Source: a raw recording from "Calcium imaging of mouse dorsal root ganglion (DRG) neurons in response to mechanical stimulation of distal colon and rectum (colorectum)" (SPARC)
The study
The authors image whole mouse DRGs ex vivo, still connected to the colorectum, to characterise how colorectal sensory neurons respond to mechanical and chemical stimuli and where in the ganglia they lie. VGLUT2 sensory neurons express GCaMP6f (brighter when calcium rises).

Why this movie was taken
It is one of many recordings across ganglia, mice and stimuli, not chosen for its content. It shows the L1 ganglion of a male mouse, 18.7 weeks, zymosan group (not explained in the record). The file name indicates mucosal shear, fluid flow along the colorectal lining; onset times are not recorded. Only a small share of a ganglion's neurons serve the colon. Widefield. Top: fluorescence as deposited, reduced in size. Bottom: same field, aligned, each spot's rise over baseline relative to its surroundings (black none, white 4%), lightly smoothed; it hides field-wide changes, and focus shifts, movement or debris can light it up. Rings or crescents there when tissue shifts are probably dust. The 175 frames are one in 12 of 2100, so brief events can be missed. No time stamps or scale; complete recordings last about 30 to 35 s.

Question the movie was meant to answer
Do any neurons in this ganglion change their calcium signal during the recording, and if so which, when and how?

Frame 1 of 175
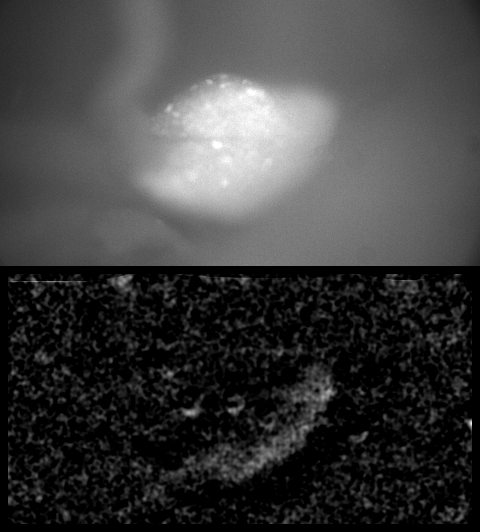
The L1 ganglion houses the cell bodies of spinal sensory neurons, each sending one axon branch to peripheral tissue and another toward the spinal cord. A few of these neurons probably innervate the colorectum, with most serving skin, muscle and other organs. When flow shears the mucosa, mechanically gated channels in sensitive endings should depolarise them and start spikes; spikes that invade the soma open voltage-gated calcium channels, and GCaMP6f then brightens within a fraction of a second and fades more slowly. The experiment asks which somata, if any, receive such input; zymosan, often used elsewhere to inflame or sensitise the colon, may have altered their excitability.

At the start, the ganglion gives no clear sign of a responding neuron. Resolvable somata cluster along its upper margin, and one neuron near the middle is brightest, but steady brightness can reflect high GCaMP expression, resting calcium or poor health as much as firing. Most other cells merge into out-of-focus glow. The rise over baseline forms a broad band along the lower flank, far wider than a soma, which fits a slightly different tissue position or focus better than neuronal activity. Two small curved marks within the ganglion are probably dust or displacement too.

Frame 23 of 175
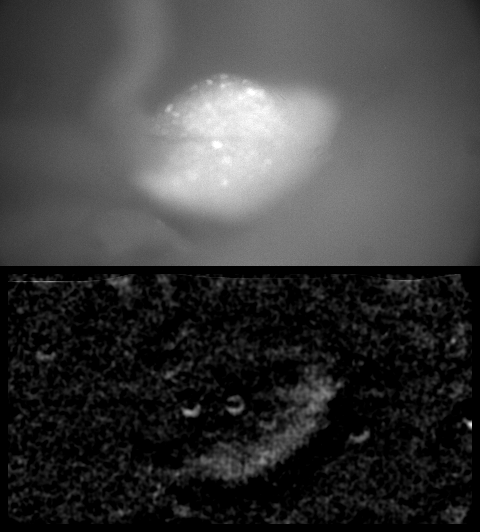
No neuron in the ganglion shows a calcium response over this interval, roughly the first four seconds if the recording has the usual length. A burst of spikes reaching a soma should make that cell brighten abruptly and then decay, but the resolvable neurons along the upper margin and the bright one near the middle hold their GCaMP6f level. A faint rise at a soma on the upper left margin was already present at the start and only flickers before weakening, so it does not count as an event.

The band along the lower flank persists without a rise and decay, which again favours a small offset in tissue position or focus. The two curved marks do not overlie the brightest neuron, and similar crescents lie outside the ganglion, where there are no somata, strengthening the dust reading.

The shear may not have begun, or the colonic neurons here may be silent, out of focus or too few to detect.

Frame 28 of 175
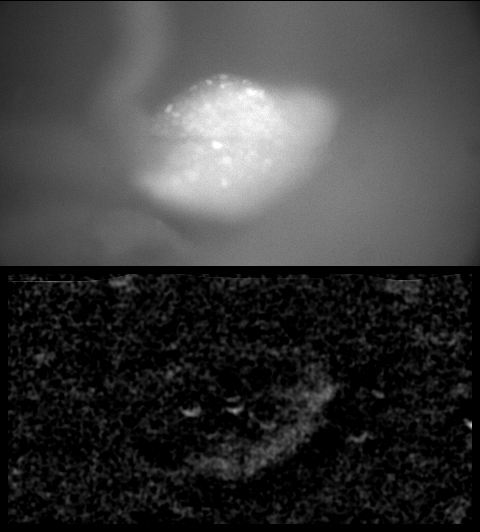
The ganglion still shows no neuronal calcium response over this interval, about one second if the recording has the usual length. The resolvable somata along the upper margin and the brightest neuron near the middle keep their GCaMP6f level, and the weak signal at the upper left margin keeps fading into the background flicker.

What changes is the tissue's position. The band along the lower flank dims along its whole length together, most clearly at the end, while the ring within the ganglion breaks into two stacked arcs and a new small crescent appears just outside the ganglion's right flank, where there are no somata. One small movement or focus change would explain all three; sensory neurons falling silent would dim as separate, soma-sized spots. The movement probably comes from flow starting to tug on the attached colorectum: another shear recording of this ganglion starts to shift at the same point, and in an L6 ganglion under the same stimulus several neurons begin to respond then. The record gives no onset, so this dates the stimulus only by inference.

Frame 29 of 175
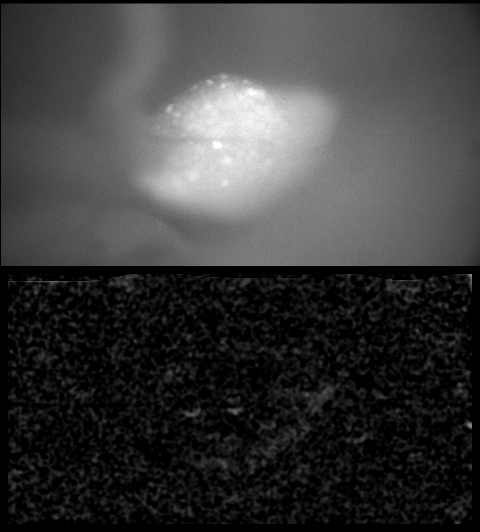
The ganglion is being displaced here, and no neuron responds. The band along the lower flank loses most of its remaining signal within one step, about 0.2 seconds if the recording has the usual length, while the two curved marks and even the background flicker weaken with it. The empty margin at the field's edge widens again, as if the deposited image had been shifted to follow moving tissue, so the weak signal probably marks the tissue passing through the position used as its baseline. A whole flank of sensory somata would be unlikely to go quiet this fast and in unison.

The resolvable somata along the upper margin and the brightest neuron near the middle keep their relative GCaMP6f brightness, with no soma-sized rise. The abruptness makes slow drift a less likely explanation. A tug through the attached colorectum as flow starts is the best candidate, because the same shift comes at the same point in another shear recording of this ganglion, although a disturbance of the bath by the same apparatus would look alike.

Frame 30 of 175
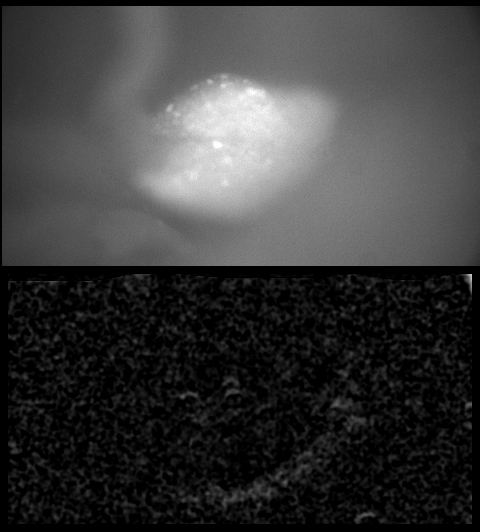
The ganglion keeps moving, and still no neuron responds. The curved marks flip from lower arcs to upper arcs together, as expected if dust fixed in the light path now lies on the opposite side of its baseline position relative to the aligned tissue.

The faint band that returns hugs the ganglion's outer lower-right border, with soft patches farther up that flank. It follows the tissue edge rather than any resolved somata, so a shift in position or focus explains it better than newly active neurons. The somata along the upper margin and the brightest neuron keep their relative GCaMP6f level. The colorectum is probably pulling on the ganglion as flow begins. Movement alone does not show that sensory endings are firing, and no soma here answers at once, unlike several in an L6 ganglion recorded under the same stimulus.

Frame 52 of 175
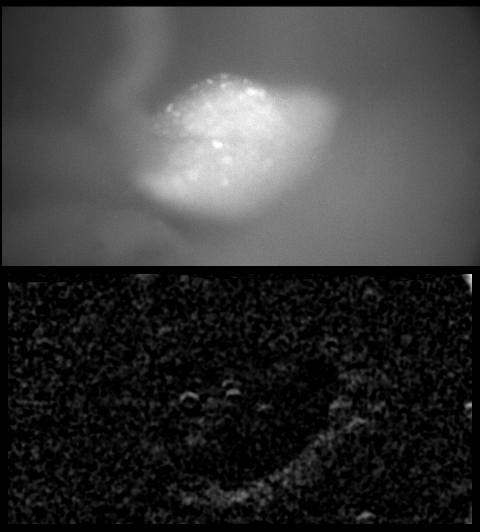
The ganglion settles into a displaced position and holds it, with no convincing neuronal response. Signal along its outer lower-right border strengthens within about a second, if the recording has the usual length, then stays nearly level for about three more. The tissue just inside the upper right flank falls below baseline at the same time. This pairing of gain outside and loss inside fits an edge that has moved or changed focus; a burst in sensory neurons would instead give soma-sized rises that decay.

The dust-like arcs sharpen and hold along with the border. A faint dash right of the brightest neuron appears with them and matches no resolved soma, so it is probably dust too. A weak patch near a blurred soma in the lower left barely exceeds the flicker. The brightest neuron and the upper-margin somata hold their GCaMP6f level.

The sustained offset probably reflects steady tension from the attached colorectum while flow runs; in a recording of this ganglion under what was probably graded colorectal distension, the tissue also shifted and returned in repeated, growing steps. If so, the neurons in focus are not excited in the first few seconds of shear.

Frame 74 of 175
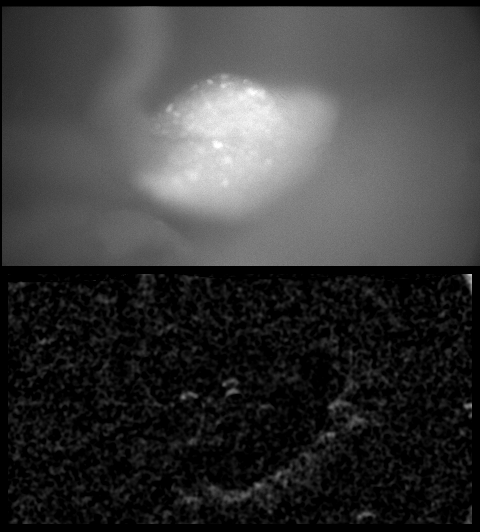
The ganglion stays in its displaced position and its neurons stay quiet for about another four seconds, if the recording has the usual length. The brightest neuron and the resolvable somata along the upper margin hold their GCaMP6f level. The weak patch near the blurred lower-left soma comes and goes within the flicker, so it gives no sign of a spike-driven calcium rise.

The border signal narrows slightly toward the lower right flank, and the left dust-like arc shortens and becomes lopsided over several frames. These gradual changes suggest that the tissue is creeping a little, probably as the preparation relaxes, rather than being jolted again.

If shear is already on, the neurons in focus are either not excited by it or fire too few spikes to lift somatic calcium above the noise. A deeper colonic neuron, or a brief weak transient, could still be missed.

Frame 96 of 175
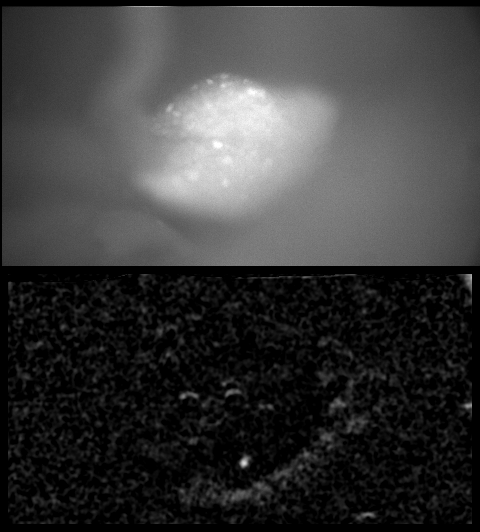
One neuron in the lower part of the ganglion now shows the first convincing calcium response. A compact, soma-sized spot, absent before, rises over a little more than a second if the recording has the usual length, to about 4% above its immediate surroundings, and then holds near that level for about another second. Such a rise fits a burst of spikes invading the soma and opening voltage-gated calcium channels. In other DRG recordings GCaMP6f resolves single spikes at up to 4 Hz (PMC6513768), so the climb and plateau probably reflect several spikes rather than one. The dust-like arcs and border signal do not jump with it, so movement is an unlikely cause; drifting debris is less likely because the spot stays in place.

This cell is below and to the right of the small resolved soma in the lower ganglion, and does not stand out at rest, showing that baseline brightness does not predict responsiveness. The brightest neuron and upper-margin somata remain quiet. Such selectivity fits a sparse colonic afferent. If flow began when the ganglion shifted, though, this cell fires only about ten seconds later, so slow recruitment or spontaneous firing is likelier than a direct onset response.

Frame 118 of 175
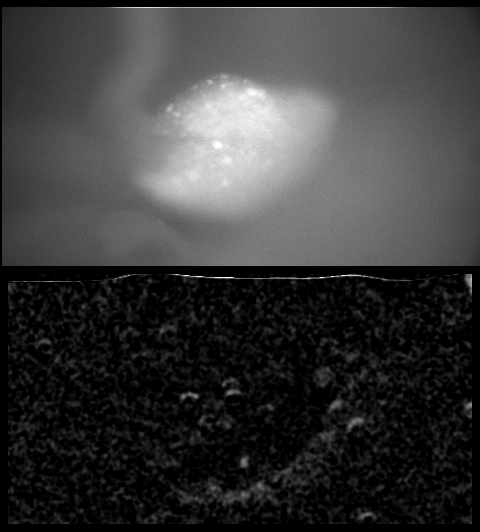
The first responding neuron partly recovers while a second fires briefly. The responder in the lower ganglion stays in place and falls from about 4% to 3% above its surroundings within about one and a half seconds, if the recording has the usual length, lingers there, and ends near 2.5%. This decay strengthens the calcium reading. GCaMP6f itself recovers faster, so a few continuing spikes, or slow calcium clearance from the soma, probably prolong it.

The second signal lies at the resolved soma just below and right of the brightest neuron. It emerges faintly, climbs unevenly for about two seconds to roughly 2%, then fades over about one second. The tissue barely moves meanwhile, and the much larger early displacement changed this soma by less than 1%, so movement is an unlikely cause and a weak, short spike burst the better explanation.

The first cell's decline pauses, with a slight rise, near the second's peak, which could hint at shared drive but is close to the noise. Upper-margin somata and the brightest neuron remain quiet.

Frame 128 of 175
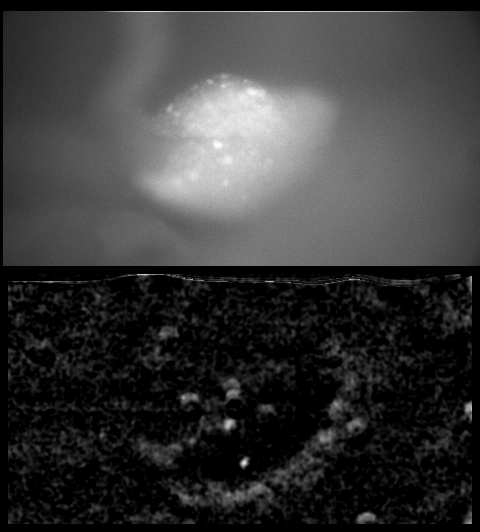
Two neurons now raise their calcium almost together, the second far more strongly than in its earlier weak burst. The resolved soma just below and right of the brightest neuron brightens as a compact spot over about a second, if the recording has the usual length, then holds near its peak for about half a second. The first responder, which had been recovering, brightens again in the same second, so it probably fired a new burst on top of its residual calcium. The arcs and border signal barely change during these rises, which makes tissue movement an unlikely cause.

Near-synchronous firing in separate somata fits a shared drive, such as shear exciting endings of two colonic afferents, although chance overlap of spontaneous bursts remains possible. Other resolvable somata, including the brightest, stay quiet.

At the end the ganglion shifts again: the whole lower flank and the arcs strengthen together. The second neuron's slight dimming at that moment therefore cannot be read as recovery. The movement follows the calcium rises, so it did not produce them.

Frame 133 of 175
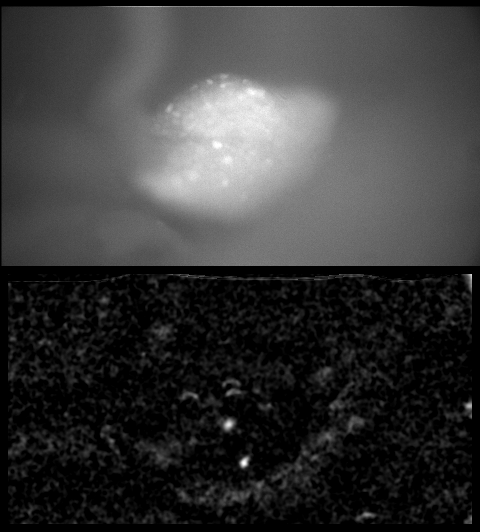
Both responding neurons hold raised calcium for about another second, if the recording has the usual length, while the ganglion eases back from its latest shift. The lower-flank band and the dust-like arcs fade together over several frames, yet the two soma-sized spots stay in place and bright. This separation strengthens the calcium reading, because signals made by displacement should have faded with the arcs.

The second neuron becomes brighter and rounder as the tissue returns. Its dip at the shift was therefore probably movement rather than recovery, as suspected, and some of its apparent gain now may be movement reversing.

GCaMP6f alone would usually begin to fade within this time, so the neurons probably keep firing, although slow clearance of calcium from the soma could contribute. Sustained firing in two cells would fit slowly adapting colonic endings if shear is still on, as the ganglion's continuing displacement suggests, but spontaneous bursts are not excluded. The brightest neuron and the upper-margin somata still show no response.

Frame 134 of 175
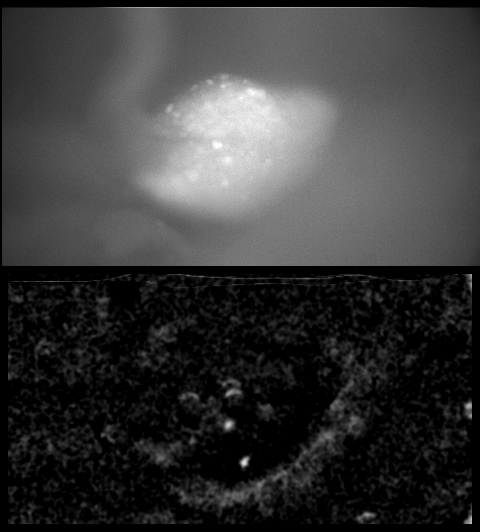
The two responding neurons begin to part while the ganglion is almost still. Measured against its immediate surroundings, the second neuron has fallen from about 4% to 2.5% over the last two steps, about 0.4 seconds if the recording has the usual length, while the first holds its level near 4%. A general focus change should have lowered both, so the second is probably firing less and starting to recover, and the first is probably still spiking.

The band along the lower flank strengthens along its whole length and the tissue just inside it falls further below baseline, which fits an edge moving or changing focus and does not suggest that neurons inside the ganglion were silenced. The deposited image itself hardly shifts at this step, so the lower panel's smoothing over time probably exaggerates the change. No third neuron clearly responds.

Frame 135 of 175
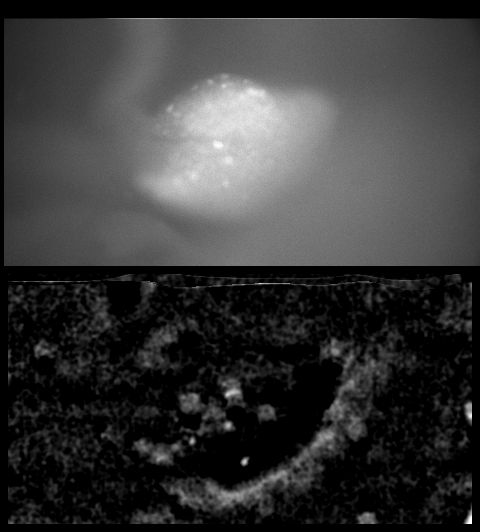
The ganglion makes its largest displacement so far, while both responding neurons keep their calcium raised. Within one step, about 0.2 seconds if the recording has the usual length, the empty margin above the field widens sharply and the flank signal strengthens and broadens. The curved marks become bright discs with dark partners just below. Dust fixed in the light path would do exactly this as the aligned tissue moves relative to it, uncovering one shaded patch and covering another, so the dust reading is now much stronger.

Both responders remain in place. They look smaller, but against its immediate surroundings the first still stands near 4%, and the second keeps the lower level, about 2.7%, to which it had already dropped. The displacement therefore adds little to the second neuron's decline, although a dark dust partner lies close to it.

A small spot strengthens at the resolved lower-left soma. It could be a third neuron beginning to fire, but its timing with the movement makes it only a candidate until it persists after the tissue returns.

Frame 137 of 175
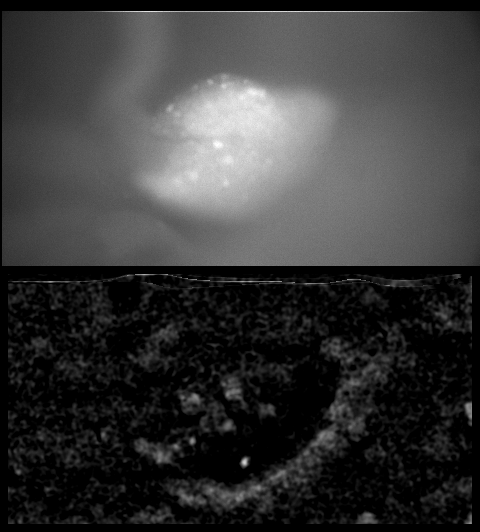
The ganglion begins to ease back from its large displacement, and the two responding neurons stay apart. It first holds its displaced position for about 0.2 seconds, if the recording has the usual length, then the empty margin narrows and the flank band and dust discs fade together.

The first responder stays compact and near 4% above its surroundings through this return, so its raised calcium does not depend on the tissue's position; continued firing or slow clearance would both explain it. The second neuron does not rebound as the discs fade and remains a weak patch below 3%, consistent with a partial calcium recovery that began before the large displacement. The somata also look blurrier in the deposited image, so defocus may add to its faintness.

The spot at the resolved lower-left soma weakens along with the movement signals, which argues against a third firing neuron there. The brightest neuron and upper-margin somata still show no distinct response.

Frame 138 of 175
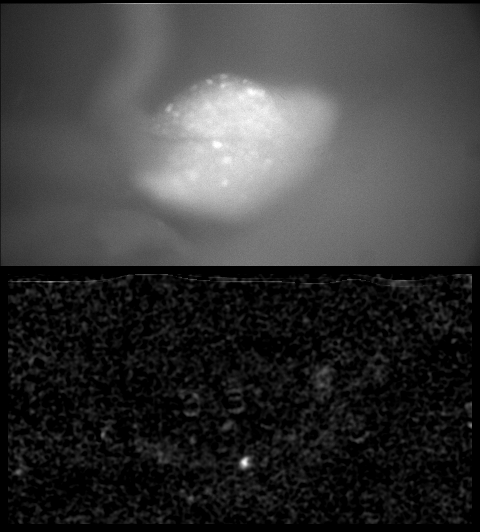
The ganglion snaps back close to where it lay at the start, and one neuron is left clearly active. Within one step, about 0.2 seconds if the recording has the usual length, the flank band almost disappears, the dust marks shrink to faint rings and the somata look sharper in the deposited image. The return probably marks the end of flow, releasing tension in the colorectum: the displacement has lasted about 20 seconds, and in an L6 ganglion under the same stimulus some neurons fall silent at about this point. Bath movement remains possible.

The first responder stays in place, now by far the strongest signal in the ganglion. It looks larger and brighter, but against its immediate surroundings it stays near 4%, so its calcium is sustained through displacement and return rather than newly raised, probably by continued spiking.

The second neuron drops to about 1% despite the sharper view, so defocus is a poorer explanation for its dimming and calcium recovery a better one. The two cells probably differ in how long they fire or how fast they clear calcium. The lower-left soma falls to flicker level, so its earlier spot was most likely movement.

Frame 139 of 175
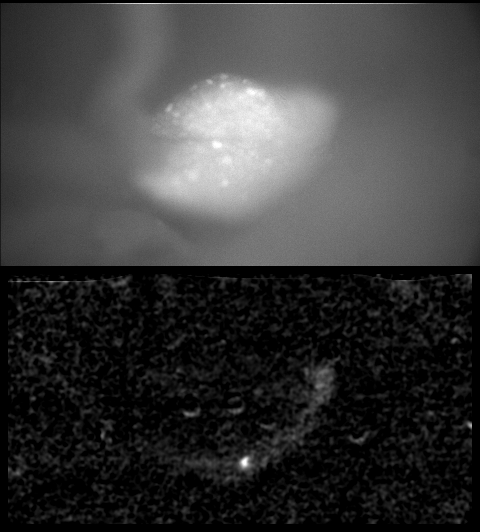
The ganglion rests close to its starting position, while one neuron keeps its calcium raised. The deposited image no longer shifts between this step and the last, so the return was already complete. The dust rings become lower arcs and a band returns along the lower and right flank because the lower panel, smoothed over time, now shows the restored position alone. This arrangement is the one seen before the early displacement, as expected if whatever pulled on the ganglion, probably tension in the attached colorectum, has let go.

The first responder stays compact at about 4% above its immediate surroundings, having held its signal in displaced and restored positions, which firmly ties it to intracellular calcium. The band now runs across this soma and may add slightly to its apparent brightness, so no new burst can be claimed. If flow has stopped, the cell is outlasting it.

The second neuron's faint patch sinks into the flicker, consistent with completed calcium recovery. A very faint small spot above and to the right of the brightest neuron is just above the flicker, too weak to call here.

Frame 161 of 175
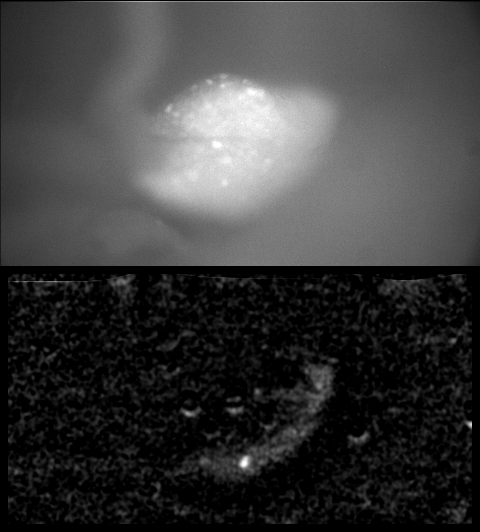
A third neuron probably raises its calcium here, while the first responder keeps its calcium high for about another four seconds, if the recording has the usual length. The third signal is a compact, soma-sized spot above and to the right of the brightest neuron. It grows slowly to about 2% over its surroundings, peaks near the middle of the interval and then declines to about 1%. The tissue stays almost still throughout and the nearby dust arcs hold, so displacement or dust explains this rise and fall poorly. No resolved soma stands out there at rest, so the cell may lie slightly out of focus. In another shear recording of this ganglion a spot at nearly the same place was bright from the start, before any shift, so this neuron may fire spontaneously.

After its first burst the first responder dimmed clearly over a similar time; now it stays compact, level at about 4% over its immediate surroundings. Slow clearance alone therefore explains the plateau less well, and the neuron is probably still spiking. If flow ended when the ganglion returned, this is an afterdischarge or ongoing spontaneous firing.

The second neuron does not clearly reappear, which supports its recovery and a shorter response in that cell. The brightest neuron and upper-margin somata remain quiet.

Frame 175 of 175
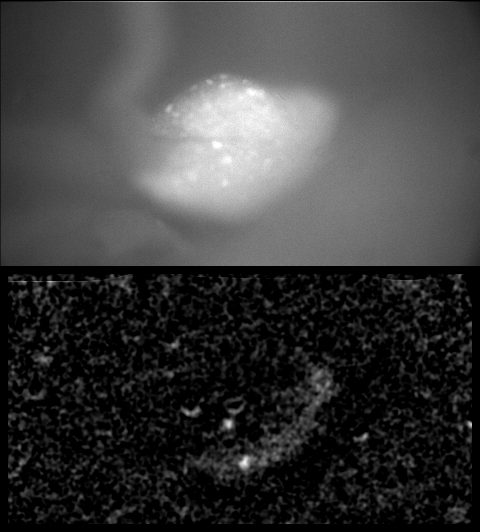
The second responding neuron fires again just before the recording ends. The soma just below and right of the brightest neuron is silent until a faint spot appears there, then brightens over little more than a second, if the recording has the usual length, to about 3% above its surroundings, and is still rising at the end. It also stands out more in the deposited image. The dust arcs hold their place and the flank band does not strengthen, so this is probably a new spike burst and not movement. Repeated rises also support its earlier events as real.

The first responder keeps its calcium raised without a matching jump, so the two neurons need not fire together. If flow ended when the ganglion returned, this burst comes several seconds after it, which suits intermittent spontaneous firing or afterdischarge better than a direct response to shear.

The third neuron's spot fades into the flicker by about the middle of the interval, completing a slow rise and fall while the tissue lay still, as a calcium transient would. Three neurons have thus changed their calcium, two strongly and one weakly, while the brightest cell and upper-margin somata never clearly do.

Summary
The L1 ganglion holds sensory neuron somata, a few probably serving the colorectum. Spikes arriving from peripheral endings open somatic calcium channels, and GCaMP6f brightens. Times assume a 30 to 35 s recording.

The ganglion shifted at about 5 to 6 s (frames 28 to 30), stayed displaced for about 20 s and returned at about 23 to 28 s (frames 137 to 138), after a few larger jolts. The shift and return probably mark flow on and off. The resolvable neurons stayed quiet until about 14 to 17 s, when a neuron in the lower ganglion raised its calcium (from frame 85). It partly recovered while a second neuron, just below and right of the brightest soma, fired weakly (frames 103 to 117). Both rose together at about 20 to 25 s (frames 119 to 124). The second then faded (frames 133 to 139), while the first stayed raised to the end. After the tissue returned, a third neuron rose weakly and recovered (frames 139 to 165), and the second rose again in the last second or so (frame 175).

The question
Yes: two neurons convincingly changed their calcium signal, and a third probably did. The lower neuron rose to about 4% over its surroundings, fell to about 2.5% by frame 118, rose again and stayed near 4% through frame 175. The neuron beside the brightest soma rose three times, to about 2%, 4% and 3%. The third, above and to the right of the brightest soma, reached about 2% near frames 149 to 153 while the tissue was still. All held their places, and their time courses did not follow the movement. The brightest neuron and upper-margin somata showed no clear response.

The movie answers which, when and how clearly for two cells, and less firmly for the third, but only partly for the ganglion, because many somata are blurred. It cannot show that shear caused the responses.

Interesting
1. The timing fits shear poorly. Another shear recording of this ganglion starts to shift at the same point, and several L6 neurons in that stimulus series start responding there, so I am fairly confident of flow onset, less so of its end. The lower neuron fired about 10 s after onset and outlasted the return. Splanchnic nerves, which serve thoracolumbar ganglia, carry few mucosal afferents but also mesenteric ones excited by stretch of the mesentery (PMC6288476), so a tug on the tissue is an alternative drive. Flow records, stimulus-free recordings and untreated mice, for any zymosan effect, would help.

2. The lower neuron partly recovered over about 4 s after its first rise, yet its later plateau lasted about 10 s without clear decline. Continued spiking seems likelier than slow clearance, with moderate confidence. Somatic recording during imaging, or blocking axonal conduction mid-plateau, would separate them.

3. The cells differ across stimuli. In a recording of this ganglion at the same focus, probably under distension, the second neuron brightened early and the lower one did not, while that recording's strongest responder is silent here. The third cell's site was bright before the shift in the other shear recording. Some of this firing may be spontaneous; I am unsure how much. Repeated trials and retrograde tracing from the colon would help.

